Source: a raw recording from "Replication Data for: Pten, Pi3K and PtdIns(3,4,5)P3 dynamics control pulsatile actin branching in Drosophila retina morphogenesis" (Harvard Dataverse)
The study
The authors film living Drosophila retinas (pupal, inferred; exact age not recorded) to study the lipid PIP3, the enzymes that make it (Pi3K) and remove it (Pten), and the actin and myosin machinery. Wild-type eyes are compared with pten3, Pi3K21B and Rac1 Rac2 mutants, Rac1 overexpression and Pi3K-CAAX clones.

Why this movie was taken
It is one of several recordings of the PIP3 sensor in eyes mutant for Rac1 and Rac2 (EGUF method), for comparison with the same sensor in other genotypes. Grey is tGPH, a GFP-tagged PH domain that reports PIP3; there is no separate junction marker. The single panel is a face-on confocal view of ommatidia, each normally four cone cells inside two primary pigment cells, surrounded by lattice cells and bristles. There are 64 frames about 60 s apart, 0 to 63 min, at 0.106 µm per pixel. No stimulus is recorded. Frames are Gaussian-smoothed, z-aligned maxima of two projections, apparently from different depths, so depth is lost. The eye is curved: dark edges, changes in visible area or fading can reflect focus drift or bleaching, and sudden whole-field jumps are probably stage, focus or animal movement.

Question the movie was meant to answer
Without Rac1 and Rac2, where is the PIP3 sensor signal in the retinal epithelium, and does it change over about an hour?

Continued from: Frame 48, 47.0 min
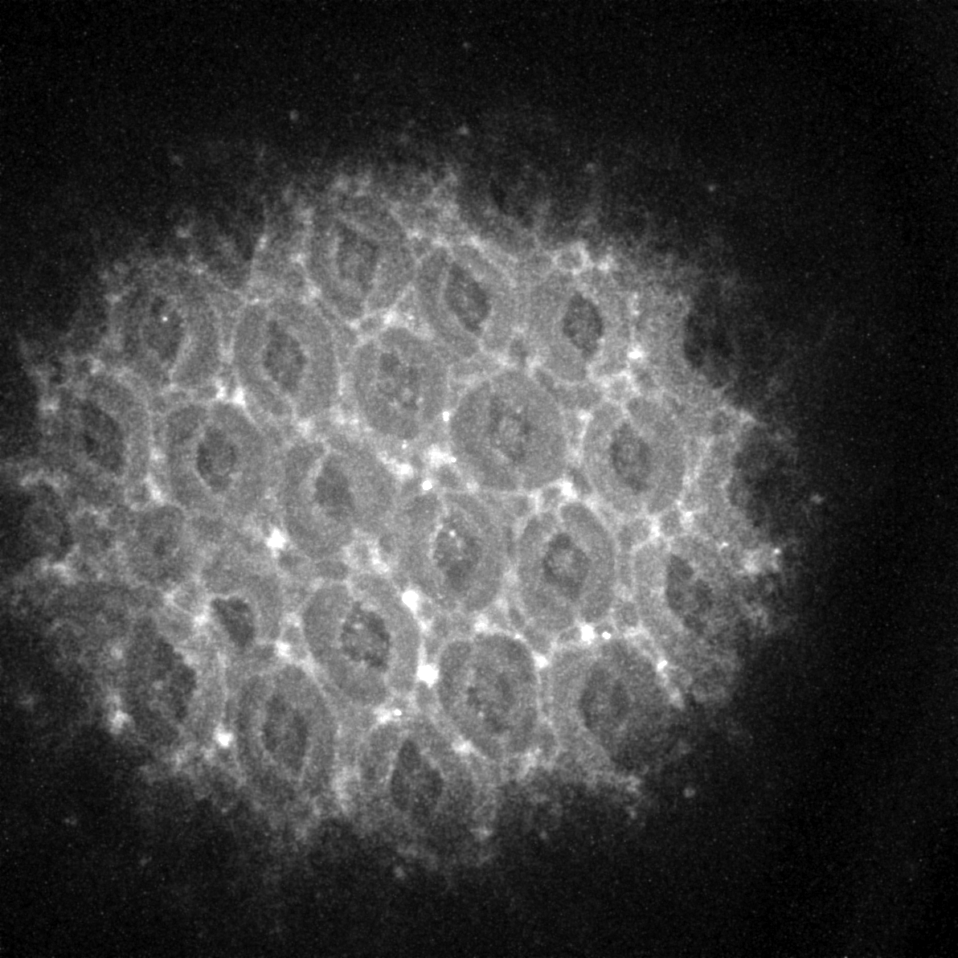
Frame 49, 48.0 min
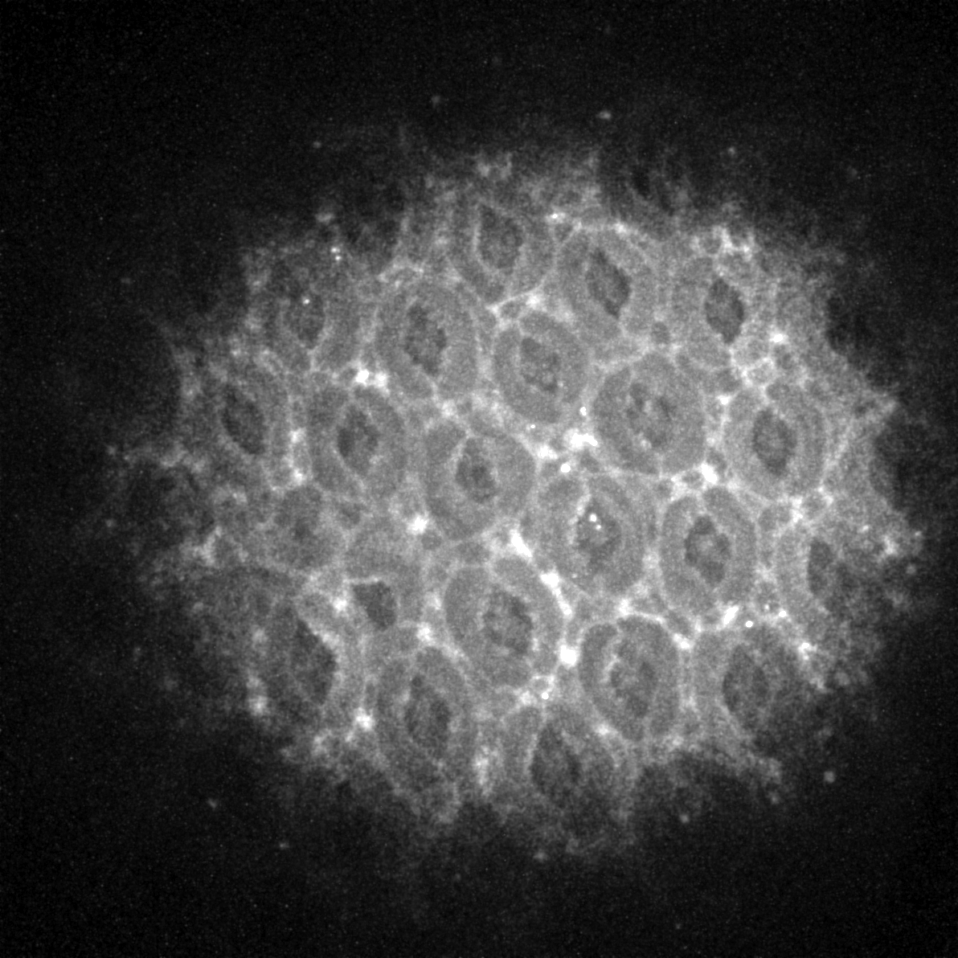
The whole eye is carried sideways by more than an ommatidium's width in one minute, while the ommatidia keep their arrangement. This is far too fast and uniform for cell rearrangement, and is probably animal or stage movement. The primary cells still enclose the same cone cells, with no evident neighbour exchange.

Once the displacement is followed, most bright lattice corners turn out to be the same ones, so their tGPH enrichment belongs to particular cells. The intense corner beside the lower central ommatidium has drawn out into a strip along the lattice, and the loose foci just above it have become a brighter patch. The next corner down stays compact, while the left-hand focus above the lower-right ommatidium elongates and weakens slightly. Local PIP3 turnover could explain this, but the jump also alters tilt and focus, and the movement may strain the lattice, so a one-minute change here is weak evidence.

Over the central cone cells, two puncta are now more prominent, perhaps endosomes.

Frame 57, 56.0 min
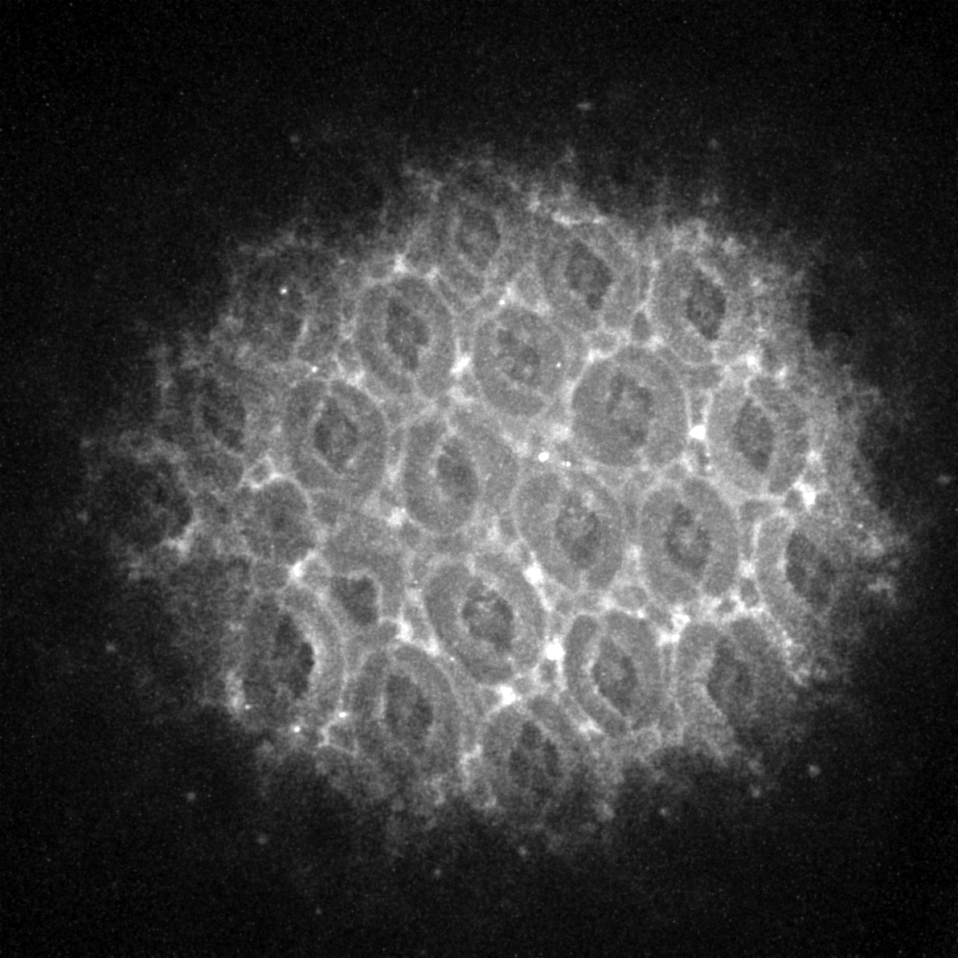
Lattice corners continue to gain and lose PIP3 separately, so the jump at 48 min neither synchronised nor stopped this behaviour. The clearest event is a third lighting of the corner right of the ommatidium just above and right of centre: bright in the first 12 min and again from about 29 to 40 min, faint by 43 min, it rises from 51 min and is a compact focus by 55 to 56 min. The lattice above the lower-right ommatidium also has a third episode, with intense elongated foci at 48 to 53 min that loosen by 56 min. One site can therefore lose and regain tGPH repeatedly, though the episodes differ in length and form.

Meanwhile, the large patch between the three central ommatidia holds until about 53 min, then disperses to leave only small puncta by 56 min. The bright corner to its right dims within the first few minutes and reveals small, dim cell profiles, and the long-lived patch below the central ommatidium opens around another at about 50 min and is nearly gone by 56 min. The strip beside the lower central ommatidium condenses, weakens around 51 min and is compact again by 55 min, and the corner toward the right margin brightens by 53 min.

This still fits local Pi3K and Pten balance without Rac1 and Rac2, although cell contraction or membrane folding could concentrate tGPH similarly.

The two puncta over the central cone cells fade by 51 min, perhaps as endosomes move or lose PIP3. Primary cells remain evenly labelled, without evident neighbour exchange.

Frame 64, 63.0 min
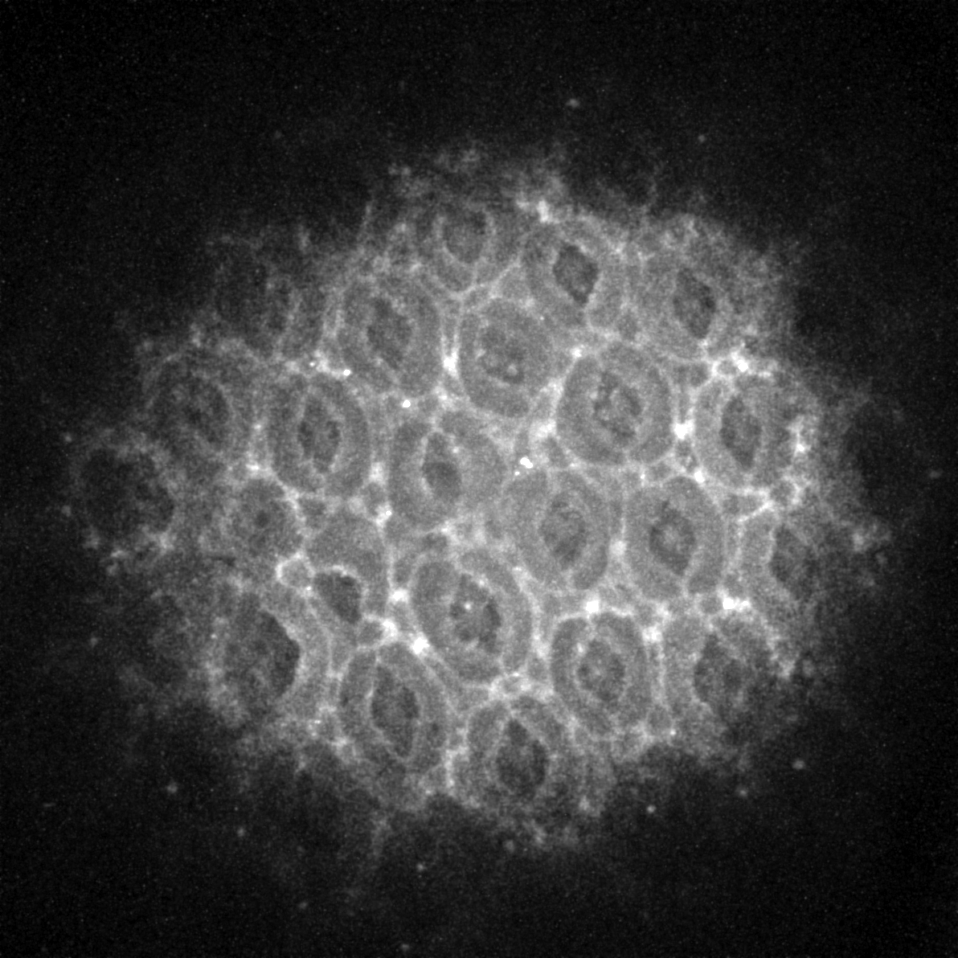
Individual lattice corners keep changing their PIP3 independently to the end. The strong tGPH corner beside the lower central ommatidium, lit since 36 min, holds until about 61 min, then largely disperses by 62 to 63 min. The compact focus on the inner side of the right-hand ommatidium, now in its third bright spell, dips only slightly at 58 to 59 min and is at its most intense at 62 to 63 min. Its last two spells peak about 25 min apart, too few to establish a rhythm. Two other compact patches, toward the right margin and in the lower left, open into rings around small, dim cell profiles. Those cells probably widen or unfold there, so changing cell shape likely explains part of the tGPH signal, though focus may contribute.

A punctum brightens over the lower central cone cells by 60 min and persists, perhaps an endosome.

Over the hour, tGPH stays enriched in the lattice and fluctuates locally over minutes without Rac1 and Rac2, so these GTPases are probably not essential for lattice PIP3 or for its turnover. Whether they shape where along each cell PIP3 gathers needs matched comparison with wild type, and regular pulsing remains unproven. Primary cells stay evenly labelled, without evident neighbour exchange.

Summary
The pupal retina keeps each cone cell group wrapped by primary pigment cells, within a lattice whose membranes probably make and remove PIP3 locally through Pi3K and Pten. In this Rac1 Rac2 mutant eye, tGPH is highest in the lattice, intermediate and even in the primary cells, and generally lowest over the cone cells from 0 to 63 min. Individual lattice corners brighten and fade over minutes, out of step with one another, while the average lattice enrichment stays steady. Some corners recur. The one right of the ommatidium just above and right of centre is bright at 0 to 12, 29 to 40 and 51 to 63 min; the one beside the lower central ommatidium is bright at 0 to 15 min, dim by 25 to 35 min and bright again from 36 to about 61 min; the lattice above the lower-right ommatidium peaks near 21 to 23, 36 to 42 and 48 to 53 min. The patch below the central ommatidium disperses at 25 to 26 min, recovers by 28 to 29 min and is nearly gone by 56 min. At 48 min the whole eye is displaced, probably by animal or stage movement, yet the arrangement and most bright corners survive. No neighbour exchange is evident.

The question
The movie answers partly. Without Rac1 and Rac2, the PIP3 sensor is enriched in the lattice, as foci and strips concentrated at corners; the frames at 0, 23, 37, 48 and 63 min all show this. The overall pattern holds for the hour while individual sites fluctuate. Similar numbers of corners rise and fall in each stretch of the movie, which argues against bleaching alone, and neighbouring corners are essentially uncorrelated. Each site's brightness resembles itself for only about 5 to 6 min, with no shared period up to 24 min, so recurrence is shown but regular pulsing is not. In two wild-type recordings of the same sensor, tGPH more often lights whole stretches of a lattice cell's outline: roughly a quarter to a third of bright patches are clearly elongated, against about one in nine here and in another mutant eye. Rac may therefore help spread PIP3 along contacts, but those lattices look less mature and were projected differently, so this is only a lead. Without a membrane or junction marker, PIP3 turnover cannot be separated from membrane folding, cell contraction or focus. Mtl could also supply residual Rac-like activity.

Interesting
1. Bright lattice patches open into rings around small, dim cell profiles, clearest at 60 to 63 min and seen elsewhere at 46 and 50 min. Compact patches may partly be small cells with crowded or folded membranes, coupling tGPH to cell area. Confidence is moderate. Imaging tGPH with a neutral membrane marker and a junction marker, at separate depths, would test this.

2. In one central ommatidium, a bright focus at the seam between the two primary cells is present at 0 to 6 min, absent at 7 to 10 min, back in the same place from 11 to 37 min, missing at 38 min, a line about 2 µm long at 39 min, and gone from 40 min. Its fixed position favours a recurring membrane fold or docking site over a roaming endosome. Recurrence is certain, identity is not. Faster imaging with endosome markers and a PIP3-binding-dead PH control would help.

3. One ommatidium in the lower left keeps a wedge-shaped core that seems enclosed on one side only, beside an unusually small, round neighbour, at 0, 23, 37, 48 and 63 min. A primary cell may be missing or misplaced, although tilt near the eye's edge could mimic this. Confidence is low to moderate. Junction staining and counts across mutant and wild-type eyes would test it.

